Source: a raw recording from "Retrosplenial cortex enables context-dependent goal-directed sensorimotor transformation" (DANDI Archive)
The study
Thirsty head-fixed mice can earn water by licking within 1 s of a 3 ms whisker deflection, but only during one of two background noises; licking after a 10 ms tone is always rewarded. The authors ask how context changes cortical activity between sensation and movement.

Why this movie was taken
One of many session recordings, not chosen for its content. Awake male, left dorsal cortex, widefield through the skull; no single cells. jRGECO1a (line inferred): brighter means more population calcium, but blood volume also alters brightness. One dF/F panel, each pixel's 25th percentile subtracted, -2.9% black to +13.4% white; no haemodynamic, motion or bleaching correction. Anterior right, lateral up, midline at bottom; top right corner is outside the brain and can flicker. 200 frames, 0-29.85 s, 15 raw frames (100 Hz) averaged each; 27.8 µm pixels, enlarged 2x. Brown noise (whisker rewarded): whisker 2.9 s, lick ~3.3 s, water; tone 12.0 s, lick ~12.3 s, water; no-stimulus trial 19.1 s, no lick response; whisker 29.7 s, lick after clip. Other movements unlisted. Approximate atlas (x,y %): whisker S1 (36,42), S2 (34,26); auditory (26,18); tongue/jaw S1 (61,41), M1 (74,52); anterolateral motor (80,66); whisker M1/M2 (70,81); retrosplenial (43,90).

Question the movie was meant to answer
Does brightness change around each event, where and when, and do the trial types differ?

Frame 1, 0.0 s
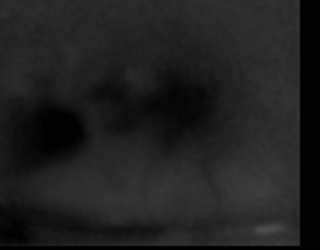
The system is the left dorsal cortex of an awake, thirsty mouse, in which sensory, motor and association areas exchange signals through thalamus and long-range cortical axons. When neurons fire, calcium enters and binds jRGECO1a, so each pixel reports the pooled calcium of many cell bodies, dendrites and axons. Active tissue also draws in blood, whose haemoglobin absorbs light and can dim the signal a second or so later. From other work, a whisker deflection first excites whisker S1 and S2, then whisker motor cortex; licking engages tongue/jaw and anterolateral motor areas. The experiment asks how brown noise, which makes the whisker touch worth a lick, shapes that passage from touch to action, with the tone as an always-rewarded comparison.

Now, about 2.9 s before the touch, the cortex shows no broad activation: most areas lie near their own low baseline. Activity is not uniform, however. A posterior area, probably visual cortex, is clearly below baseline, as are the tongue/jaw S1 region and, more weakly, patches around whisker S1. These neurons may be unusually quiet between movements, or local blood volume may be high; one frame cannot separate these. The dim posterior midline and small bright anterior midline streak probably reflect large vessels rather than neurons.

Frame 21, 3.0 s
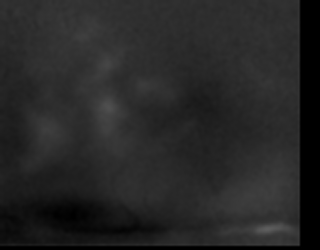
The whisker touch has probably just reached cortex. Whisker S1 brightens within the 0.15 s that contains the deflection, and a second focus at S2 follows by 3.0 s as S1 begins to fade. From other work, whisker S1 and S2 respond first, then orofacial cortex briefly quietens (PMC8285666). Here tongue/jaw cortex, active at 2.6–2.7 s, does drop below baseline as the touch arrives, although a frontal wave may simply have ended. The touch response is modest, about 1–2% and no larger than the spontaneous waves before it, and the S1 site already glowed weakly at 2.7 s, so place and timing are only moderate evidence. A faint anteromedial glow near whisker motor cortex could be early spread, or left over from the frontal activity at 2.5 s.

Before the touch, activity shifted unprompted: a deep trough filled posterior visual cortex until about 0.75 s and rebounded by about 1.1 s, activity peaked there and toward retrosplenial cortex at 1.5 s, then a frontal band, including the orofacial region, lit up at 2.5 s. Unlisted movements or arousal may drive this. The quick visual rebound favours a neuronal pause over slow blood volume. Posterior medial cortex has now dimmed; the cause is unclear.

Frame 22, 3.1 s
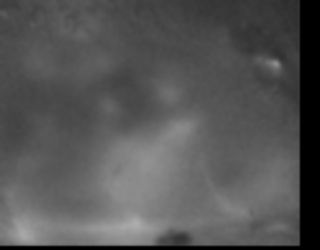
Within about a quarter of a second of the touch, and just before the listed lick at ~3.3 s, activity has spread from the whisker foci to nearly the whole dorsal cortex. The strongest broad rise lies medial and anterior to whisker S1, probably in limb and trunk S1, with a brighter strip toward forelimb cortex. The mouse may already be shifting its body or limbs, so these neurons could carry movement commands and sensory feedback as well as spread from the touch.

Whisker S1 keeps a small focus, while S2 no longer stands out. A spot just posterolateral to the tongue/jaw S1 site brightens again, after a weaker glow there at 2.4–2.7 s before the touch, and may mark orofacial cortex engaging. Anterolateral motor cortex rises only with the general increase.

The rise is too fast for blood flow alone. However, the posterior midline's flip from dark to bright, the sharp anterolateral spot and the thin curved anteromedial line suggest brain motion shifting vessels or edges, which probably also weakens any neuronal reading of the earlier midline dimming.

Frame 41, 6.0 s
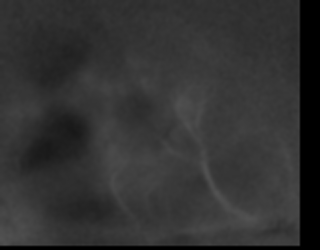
The cortex goes through a lick-and-reward phase, then returns close to its low baseline. By 3.6 s, after the listed lick, limb/trunk S1 and its forelimb end brighten strongly, as does a compact focus just posterolateral to the tongue/jaw S1 mark. That focus grows from the earlier spot, supporting orofacial cortex; its neurons probably receive touch and jaw feedback during licking and drinking. Whisker S1 stays comparatively dim, so the large response follows action more than the original touch.

The orofacial focus fades by about 4.5 s. Limb/trunk activity wanes, rebrightens at 5.1 s and fades by about 5.7 s, perhaps through another posture or limb movement. As it falls, a compact focus flashes at whisker S1 at 5.4 s, at least as sharp as the one at the touch but with no listed deflection. Whisking or self-touch could drive it, so an S1 focus alone does not identify the task stimulus.

By 6.0 s, posterior visual cortex dips again; neuronal quieting or delayed blood volume could explain this. The anteromedial line is now clearly a branching vessel, visible after the anterolateral motion-like spot vanished, so motion alone was an incomplete explanation; a vascular change probably contributes.

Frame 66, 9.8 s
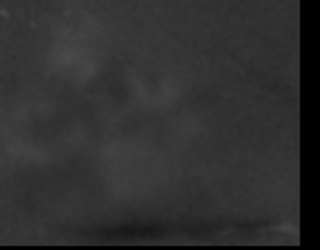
Between task events, the cortex generates a series of short pulses, then settles by 9.8 s. Limb/trunk S1 peaks at about 6.9, 7.7, 8.6 and 9.3 s, with no listed stimulus or lick, and falls to near baseline between pulses. Whisker S1 peaks with it or within 0.15 s each time, and at 8.6 s forms a compact focus sharper than the one at the touch. The mouse probably moves in repeated bouts that engage limbs and whiskers together, which supports a movement reading of part of the earlier post-lick response. Anterolateral motor cortex stays low through the first three pulses, and the orofacial site glows only weakly, near 9.5 s. The last pulse is more widespread and comes with the anterolateral spot, so motion probably inflates it.

Visual cortex recovers from its 6.0 s dip by 6.3 s, favouring neuronal quieting over blood volume. The branching vessel instead fades over seconds, fitting a slow vascular change. A weak patch near auditory cortex flickers at 6.3 s and rises again from 9.0 s before any tone, showing that its baseline also fluctuates.

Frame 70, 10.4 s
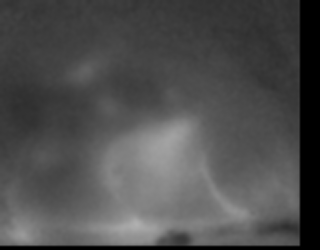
With no listed stimulus or lick, and still 1.6 s before the tone, the cortex launches another movement-like episode. Its order is clear: a small focus at the forelimb end appears faintly at 10.1 s, strengthens at 10.2 s, then limb/trunk S1 behind and medial to it brightens abruptly by 10.4 s. Forelimb neurons probably lead as the mouse starts to move a paw or its body, with limb and trunk feedback following. The resemblance to 3.1 s weakens the idea that the touch alone caused that spread.

Separately, the patch near auditory cortex peaks at 9.9 s and fades. A new focus then appears between the auditory and S2 sites, with a fainter one at whisker S1, possibly from whisking or self-touch.

The anteromedial vessel returns within about 0.3 s as the midline flips from dark to bright, too fast for blood flow alone. Brain motion probably contributes, so midline and retrosplenial brightening is poor evidence of firing.

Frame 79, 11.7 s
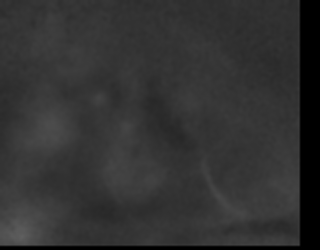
The movement-like episode peaks and ends before the tone. Forelimb and hindlimb/trunk cortex peak together near 10.5 s, but forelimb cortex falls by about 40% by 10.8 s, while a compact area behind and medial to it, probably hindlimb/trunk S1, nearly holds its level to about 11.0 s and fades to near baseline by 11.7 s. Indicator decay stretches both fades and cannot by itself explain this difference, so forelimb neurons probably stop first while hindlimb or trunk feedback continues. Part of the forelimb strip is now darker than its surroundings, about 1.2 s after its peak, which fits delayed blood inflow or neuronal quieting.

The focus between the auditory and S2 sites persists to about 11.3 s, and a patch at and just posterior to the auditory site then flashes at 11.4 s without a tone. Posterior cortex, probably visual, rises from 11.1 s as limb activity wanes, leaving a weak patch, perhaps from arousal or eye movement. Medial brightness drops by 10.8 s while limb cortex stays active, supporting a motion contribution there.

With the tone 0.3 s away, auditory and orofacial cortex are quiet, a favourable baseline.

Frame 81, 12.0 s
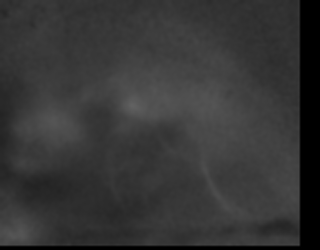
The face region of cortex becomes active around the tone, but it starts too early for the tone to be the clear cause. By 11.8 s, just before the listed onset, a diffuse glow has risen at tongue/jaw S1. By 12.0 s it spans a broad lateral and anterior band, with a brighter focus just anterior to the whisker S1 mark. A facial movement, whisking or preparation to lick could drive this; the listed lick is still 0.3 s away. Auditory cortex shows no distinct focus, though this frame may catch only the tone's first moments. The favourable baseline noted at 11.7 s therefore did not last.

Hindlimb/trunk S1 keeps fading as the earlier movement response ends, while posterior, probably visual, cortex stays active. Cortex near the retrosplenial area darkens sharply at 11.8 s and largely recovers one frame later, too fast for blood volume alone. Brain motion probably contributes, since a faint vessel-like line appears nearby, but brief neuronal quieting remains possible.

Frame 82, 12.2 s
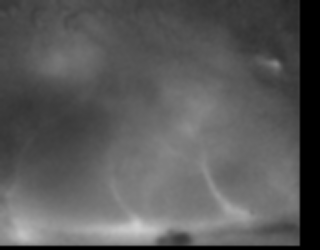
The tone has probably now reached auditory cortex: a compact patch lights up at and just posterior to the auditory site, which showed no focus one frame earlier. From other work, sound reaches this cortex through the auditory thalamus within tens of milliseconds, so the timing fits. A weaker patch rose here without a tone at 9.9 s, but this one is brighter and appears abruptly.

At the same time, most anterior and medial cortex brightens, including tongue/jaw S1, with a small focus just medial to it, probably at the forelimb end. Whisker S1 stays comparatively dark and its nearby focus is gone, unlike after the touch. The shared broad rise just before both licks probably reflects starting to move, while the sensory foci differ by stimulus.

Motion confounds this rise: the midline, branching vessels and anterolateral spot flip bright together, as at 3.1 s. The abrupt loss of the posterior, probably visual, patch may be neuronal quieting or this same motion.

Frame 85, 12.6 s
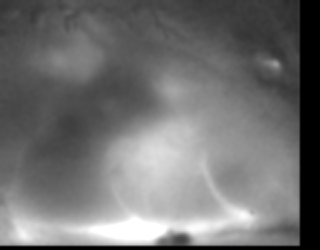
Around the listed lick at ~12.3 s, the cortex enters a lick-and-movement phase much like the one after the whisker trial. Forelimb cortex leads, reaching a plateau near 12.3 s, while hindlimb/trunk S1 behind and medial to it keeps growing and is strongest by 12.6 s, much like the forelimb lead in the unprompted episode at 10.2–10.4 s. The compact orofacial focus returns at 12.3 s just posterolateral to tongue/jaw S1 and persists, strengthening its link to licking, probably through jaw and tongue feedback. Anterolateral motor cortex again rises only with its surroundings.

The patch near auditory cortex keeps strengthening to 12.6 s, half a second after the brief tone, and extends toward S2. Indicator decay alone would let it fade, so licking or water sounds, or S2 input, probably contribute. A small focus flashes at whisker S1 at 12.3 s and is nearly gone by 12.6 s, probably from whisking or self-touch. This weakens the 12.2 s contrast between the stimuli. Posterior, probably visual, cortex rises at 12.3 s with the general increase and slips only slightly by 12.6 s. The midline saturates, so retrosplenial firing cannot be judged.

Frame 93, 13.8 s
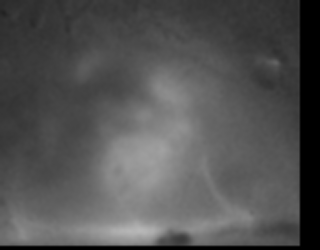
The cortex passes through a second and a weaker third movement cycle and then winds down, while the licking-related face activity holds on. Forelimb cortex brightens again at 12.8 s, and by 13.1 s the peak has moved back and medially into hindlimb/trunk S1, so the shift described at 12.6 s was not a single pass; forelimb cortex recovers once more at 13.5 s. The mouse probably makes repeated paw or postural adjustments while drinking, and limb and trunk feedback follows. Hindlimb/trunk S1 is still active at 13.7 s and begins to fade by 13.8 s.

The orofacial focus remains about 1.5 s after the listed lick, longer than after the whisker trial, perhaps because licking continues. A weak patch now joins it anterior to whisker S1, possibly from other face contact.

The auditory patch is gone by 13.1 s, leaving a narrow one near S2 that fades slowly, so the two probably have different drivers. Midline and vessel brightness drops by about a third between 13.3 and 13.5 s while hindlimb/trunk S1 holds steady, again pointing to motion there.

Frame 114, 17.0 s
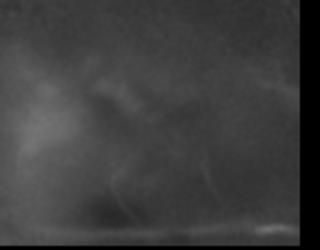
The cortex passes from licking-related activity through further hindlimb/trunk bouts to a posterior state, with no listed stimulus. The orofacial focus ends by 14.4 s, leaving a dark patch over its former site and the area anterolateral to whisker S1. This fits reduced jaw and tongue feedback after licking stops, with quieting or delayed blood inflow adding to the dip.

Hindlimb/trunk S1 rebounds twice, at 14.7 and 15.9 s, with a low at about 15.5 s, while forelimb cortex responds about half as much. Strong forelimb activation therefore need not accompany every bout, and the mouse may be adjusting posture or its hind limbs. Whisker S1 brightens soon after each bout, at 15.0 and 16.5 s, without a deflection, possibly from whisking.

Posterior, probably visual, cortex jumps from about 2% to 7% within 0.15 s at 15.8 s, its strongest activation so far, alongside the last bout. Movement therefore does not always suppress it; arousal, eye movement or a light change could drive so abrupt a rise. It outlasts the limb response, sinking to about 4% by 17.0 s. A weak band then appears near whisker S1 without a deflection. Cortex near retrosplenial darkens beside a visible vessel, so vascular change or motion remains possible.

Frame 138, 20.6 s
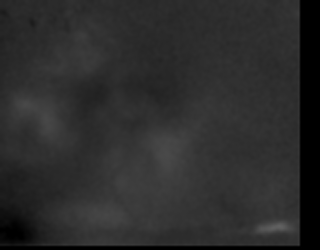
The cortex settles into a quiet state, and the no-stimulus trial at 19.1 s passes without the broad rise that accompanied both licked trials. Limb and anterolateral motor areas stay within about 1% of baseline from 18.8 to 20.4 s, as expected if the mouse makes no lick or large movement. Only a weak rise of about 1% passes through tongue/jaw and orofacial cortex near 19.7 s, perhaps a small face movement.

Local activity continues. The band near whisker S1 breaks into small patches flanking the whisker site by 17.6 s, and a tiny focus sits at the site itself at 18.8 s, before the trial. At 19.4 s a diffuse patch lies anterior to it. Whisking or self-touch could explain these.

Posterior, probably visual, cortex ebbs by 18.6 s, starts rising again at about 18.9 s, before the trial, peaks near 20.0 s and fades by 20.6 s, perhaps through arousal or eye movement. A weak retrosplenial patch joins it at 20.0 s while midline and vessels stay dim, so firing is more plausible here than in earlier motion-like flips. At 20.6 s limb/trunk S1 weakly brightens, possibly with a small movement. The darkening posteromedial corner may be vascular.

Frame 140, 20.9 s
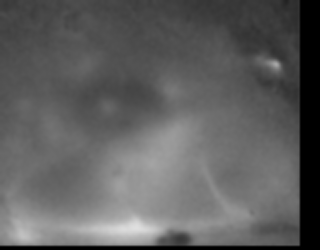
The cortex launches another unprompted movement-like episode, about 1.8 s after the no-stimulus trial and so probably unrelated to it. The weak limb/trunk patch at 20.6 s was its first sign: by 20.7 s activity spreads through limb/trunk S1 toward forelimb cortex, and by 20.9 s the whole band is much brighter. The mouse is probably shifting its body or paws. Unlike at 10.4 s, no forelimb focus clearly leads.

By 20.9 s, the compact orofacial focus returns just posterolateral to tongue/jaw S1, beside a tiny focus at whisker S1, with neither touch nor listed lick. An unlisted lick, other face movement or whisking could drive them, so neither focus by itself identifies a task event.

Midline, anteromedial vessel and anterolateral spot brighten together, so motion probably inflates the broad rise, though not easily these small foci. The posteromedial corner's flip to bright within 0.3 s makes motion more likely than the slow vascular change I suggested at 20.6 s.

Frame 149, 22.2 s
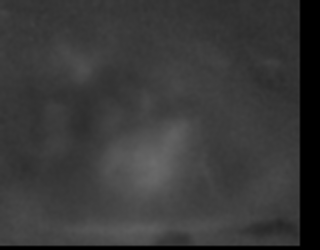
The movement-like episode peaks and then fades, and its limb response now looks clearly neuronal. By 21.3 s limb/trunk S1 through forelimb cortex is at its brightest, while the midline and anterolateral spot have dimmed sharply. Motion may have inflated the broad rise at 20.9 s, but it cannot easily explain this growth. The forelimb end weakens by 21.8 s while hindlimb/trunk S1 stays bright, the same handover as before. Forelimb cortex then briefly recovers at 21.9 s, perhaps with another paw adjustment.

The orofacial focus strengthens to about 21.2 s, is gone by 21.6 s and returns more weakly at 21.9 s, probably tracking brief face movements or unlisted licks. The tiny whisker S1 focus is nearly lost by 21.3 s.

A patch at the auditory site and toward S2 jumps up within 0.15 s at 21.8 s, to about two-thirds of the peak after the tone, and lingers weakly at 22.2 s without a tone or touch; self-made sound could drive it. An abrupt auditory patch therefore does not by itself prove an external sound. Nearly all cortex darkens between 21.9 and 22.2 s, so the limb fade probably combines falling activity with a shared motion or blood-volume change.

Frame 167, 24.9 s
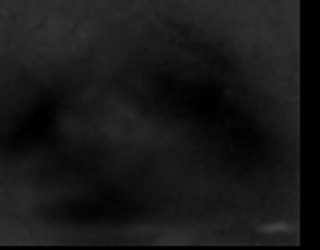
Visual cortex probably goes silent and then rebounds, without any listed event. As limb/trunk activity ends, a deep trough starts in posterior, probably visual, cortex at about 22.5 s and spreads anteriorly and medially by 23.1 s. By 23.4 s most of the same territory is bright. Two foci there, perhaps V1 and a neighbouring visual area, become clearer by 24.4 s. Blood volume cannot easily reverse this fast, and motion would not readily respect such a compact area, so the earlier suspicion of neuronal pauses is strengthened. In other work, quiet wakefulness brings large slow swings in membrane potential in several sensory areas (PMC6331430), which could pause many cells together. An eye closure or a change in light could do the same.

A small focus at the forelimb end stands out at 22.6 s and fades, perhaps a last paw movement.

By 24.9 s, visual cortex, tongue/jaw to motor cortex and retrosplenial cortex are all dark, while limb and whisker S1 are less so. This only partly resembles the state at 0.0 s, which lacked the retrosplenial dip; the visual trough at 22.9–23.1 s is instead close in place to the one at 0.3–0.8 s, so that regional pause recurs. Shared blood-volume changes or motion could deepen the 24.9 s state.

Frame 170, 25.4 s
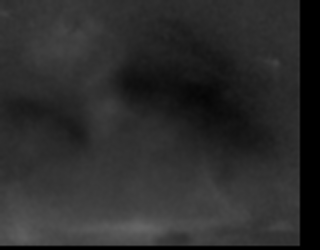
Posterior, probably visual, cortex goes through another deep pause and abrupt rebound without a listed event. Its trough expands from 24.9 s into a large oval at the display floor by 25.2 s, then mostly recovers one frame later. A dark band remains along its anterior and lateral border, so those neurons probably resume firing last. Such speed argues against blood volume, and repetition of the 22.6–23.6 s sequence strengthens the idea of synchronized pauses in a quiet brain, although an eye closure could also do this.

The pauses are regional: retrosplenial cortex recovers by 25.1 s while the visual trough still deepens, so the state at 24.9 s was not a single shared low. Tongue/jaw to motor cortex stays low, and a separate dip just anterior to whisker S1, deepest at 25.1 s, is still present. Cortex near the auditory site brightens weakly without a tone.

At 25.4 s, midline, anteromedial vessel and anterolateral spot brighten together; motion probably inflates the general rise, and a movement may be starting.

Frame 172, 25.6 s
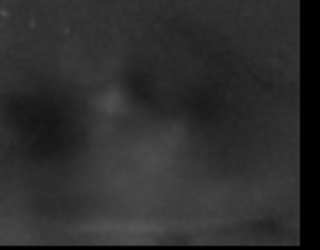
Limb and trunk cortex fires a brief burst that already subsides by 25.6 s, with no listed event. At 25.5 s limb/trunk S1 brightens, with a sharper focus at its forelimb end, so the mouse probably makes a small paw or body movement, as I suspected. Most of this fades one frame later, faster than slow indicator decay would easily allow. Motion probably inflated the peak, since the anterolateral spot and vessel fade with it.

A compact focus at the whisker S1 site instead holds as its surroundings dim, favouring local firing, perhaps from whisking or self-touch, without a listed deflection. The tongue/jaw-to-motor band climbs abruptly from its low at 25.5 s and only partly sinks back.

Posterior, probably visual, cortex drops again into a large oval trough while limb cortex rises. The recovery at 25.4 s was therefore momentary, perhaps partly motion, and I called it a rebound too soon. This dip during a probable movement also weakens the quiet-brain explanation.

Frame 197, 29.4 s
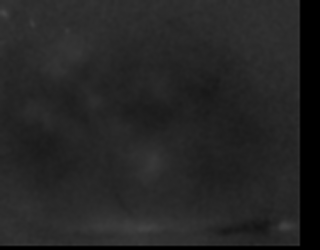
With no listed event, activity passes between sensory areas and then fades, leaving a quiet cortex about 0.3 s before the next whisker touch. By 26.3 s the limb/trunk burst has shrunk to small weak patches, while a patch brightens at and just posterior to the auditory site without a tone; it returns at 28.4–28.6 s. Self-made sound or spontaneous activity could drive it, so place alone does not mark the 12.2 s response as tone-evoked; its size and its timing after the tone matter more.

Posterior, probably visual, cortex is still low at 26.3 s, recovers by 26.9 s, is brightest at about 27.2–27.5 s and dips again by 28.1 s. These swings continue as limb activity wanes, so movement alone probably does not set them. Near whisker S1, an arc appears at 26.9 s, possibly from whisking, and is gone by 27.6 s. Tongue/jaw cortex has its own trough near 28.4 s, and whisker S1 briefly flickers at 29.1 s without a touch.

By 29.4 s only weak hindlimb/trunk and auditory patches remain. Whisker S1 and S2 lack a strong focus, and tongue/jaw cortex is low, a favourable but possibly short-lived baseline.

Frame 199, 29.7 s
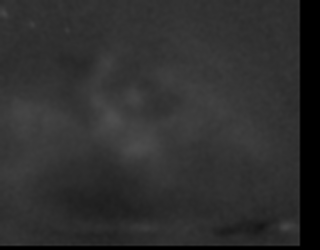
Whisker cortex may be starting to respond to the touch listed at 29.7 s. A glow now sits at the S2 site, absent one frame earlier, and a patch brightens just medial to the whisker S1 mark, with a faint arc joining them. Paired S1 and S2 activation fits the 3.0 s response. However, weak spots already flanked S1 at 29.6 s, before the touch, and a similar arc appeared at 26.9 s without one, so whisking could contribute. The baseline I called favourable was indeed short-lived.

Posterior, probably visual, cortex and hindlimb/trunk S1 also rise from 29.6 s, so they probably reflect ongoing activity rather than spread from the touch. The auditory patch fades. Posteromedial cortex, toward retrosplenial, darkens gradually; quieting, blood volume or motion could explain it.

No orofacial focus or strong limb response has appeared, as expected before the lick. With one frame at touch onset, this trial cannot settle how the touch reaches action.

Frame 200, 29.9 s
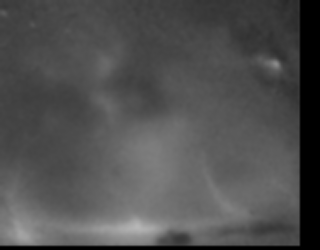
Within about 0.2 s of the touch, limb/trunk S1 and its forelimb end light up and most of the cortex brightens, as in the earlier whisker trial at 3.1 s. The mouse may already be starting to move, since its listed lick comes after the clip; spread from the touch could also contribute. S2 forms its sharpest focus of the clip, and whisker S1 keeps a compact streak about as sharp as at 3.1 s, supporting a touch response in both areas. In the first trial S1 was the sharper of the two, so the balance between them is not consistent. Posterior, probably visual, cortex loses its patch and shares little of the rise. No compact orofacial focus appears.

The midline, anteromedial vessel and anterolateral spot flip bright together, so brain motion probably inflates this rise and hides any response in whisker motor or retrosplenial cortex.

Both whisker trials and the tone trial show a broad rise before licking, unlike the no-stimulus trial. Unprompted episodes look similar, so the rise probably reflects movement more than stimulus. With one noise context, the clip cannot reveal its effect.

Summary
The dorsal cortex of this thirsty mouse links touch and sound to action, and jRGECO1a reports its pooled calcium. At the 2.9 s touch, whisker S1 brightened first and S2 followed by 3.0 s. Activity then rose broadly (3.1 s), and by 3.6 s limb/trunk S1 and a probable orofacial focus were strong after the listed lick. After the 12.0 s tone, a patch appeared at auditory cortex (12.2 s) and grew to 12.6 s. The orofacial focus returned at 12.3 s and held past 13.8 s, probably reflecting jaw and tongue feedback.

Limb activity also arose without listed events: four pulses at 6.9–9.3 s, then episodes at 10.1–11.7, 20.7–22.2 and 25.5 s. Whisker S1 foci as sharp as those at touch accompanied or followed some limb bouts (5.4, 6.9, 8.6 s), so unlisted movement probably drives much of the cortical signal. Posterior, probably visual, cortex repeatedly fell and recovered (0.0–0.8, 6.0 and 22.5–25.6 s) and jumped abruptly at 15.8 s. The no-stimulus trial (19.1 s) brought no broad rise, while the second touch (29.7 s) brought one by 29.9 s. Vessels and midline often flipped with these rises. A calcium-insensitive tdTomato recording from the study shows such flips too, but no comparable compact foci or posterior troughs, so motion and blood inflate the broad rises more than the foci.

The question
Partly. Brightness changes around the stimuli: an S1 then S2 focus at 2.9–3.0 s, both again at 29.7–29.9 s, and an auditory patch at 12.2 s. All three stimulus trials then show a broad rise before the listed lick (3.1, 12.2, 29.9 s), although face-region activity had begun by 11.8 s, before the tone. After the no-stimulus time, limb and anterolateral motor cortex stay within about 1% of baseline to 20.4 s. Trial types therefore appear to differ in sensory foci and in the broad rise. However, whisker S1 foci (8.6 s), auditory patches (11.4, 21.8, 26.3, 28.5 s) and broad rises also occur unprompted, and motion is uncorrected. With one tone, one no-stimulus trial and two touches, the differences cannot be called reliable. A single noise context says nothing about context.

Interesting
1. Forelimb activity often leads or ends before hindlimb/trunk S1 (10.2–11.7, 12.3–12.6, 12.8–13.1 s). This could be a paw movement followed by postural feedback. The order is moderately certain; the cause is a guess. Limb video and averages aligned to movement onset would test it.

2. Posterior, probably visual, cortex drops deeply and recovers within about a second (22.5–23.4 s); at 25.2–25.4 s it nearly recovers within one frame, then dips again. Synchronized neuronal pauses, eye closure or light changes could explain this; blood volume alone is unlikely. Certainty about neuronal pauses is moderate. Pupil video, haemodynamic correction and visual-cortex electrode recordings would help.

3. A patch next to whisker S1, on its anterior side, stays relatively dark while the cortex around it brightens, both unprompted (10.4 s) and after touch (29.9 s). Movement could suppress whisker input here, or this tissue may simply receive little movement drive. Certainty is low. Mapping the whisker representation, then delivering deflections during rest and movement, would separate these.

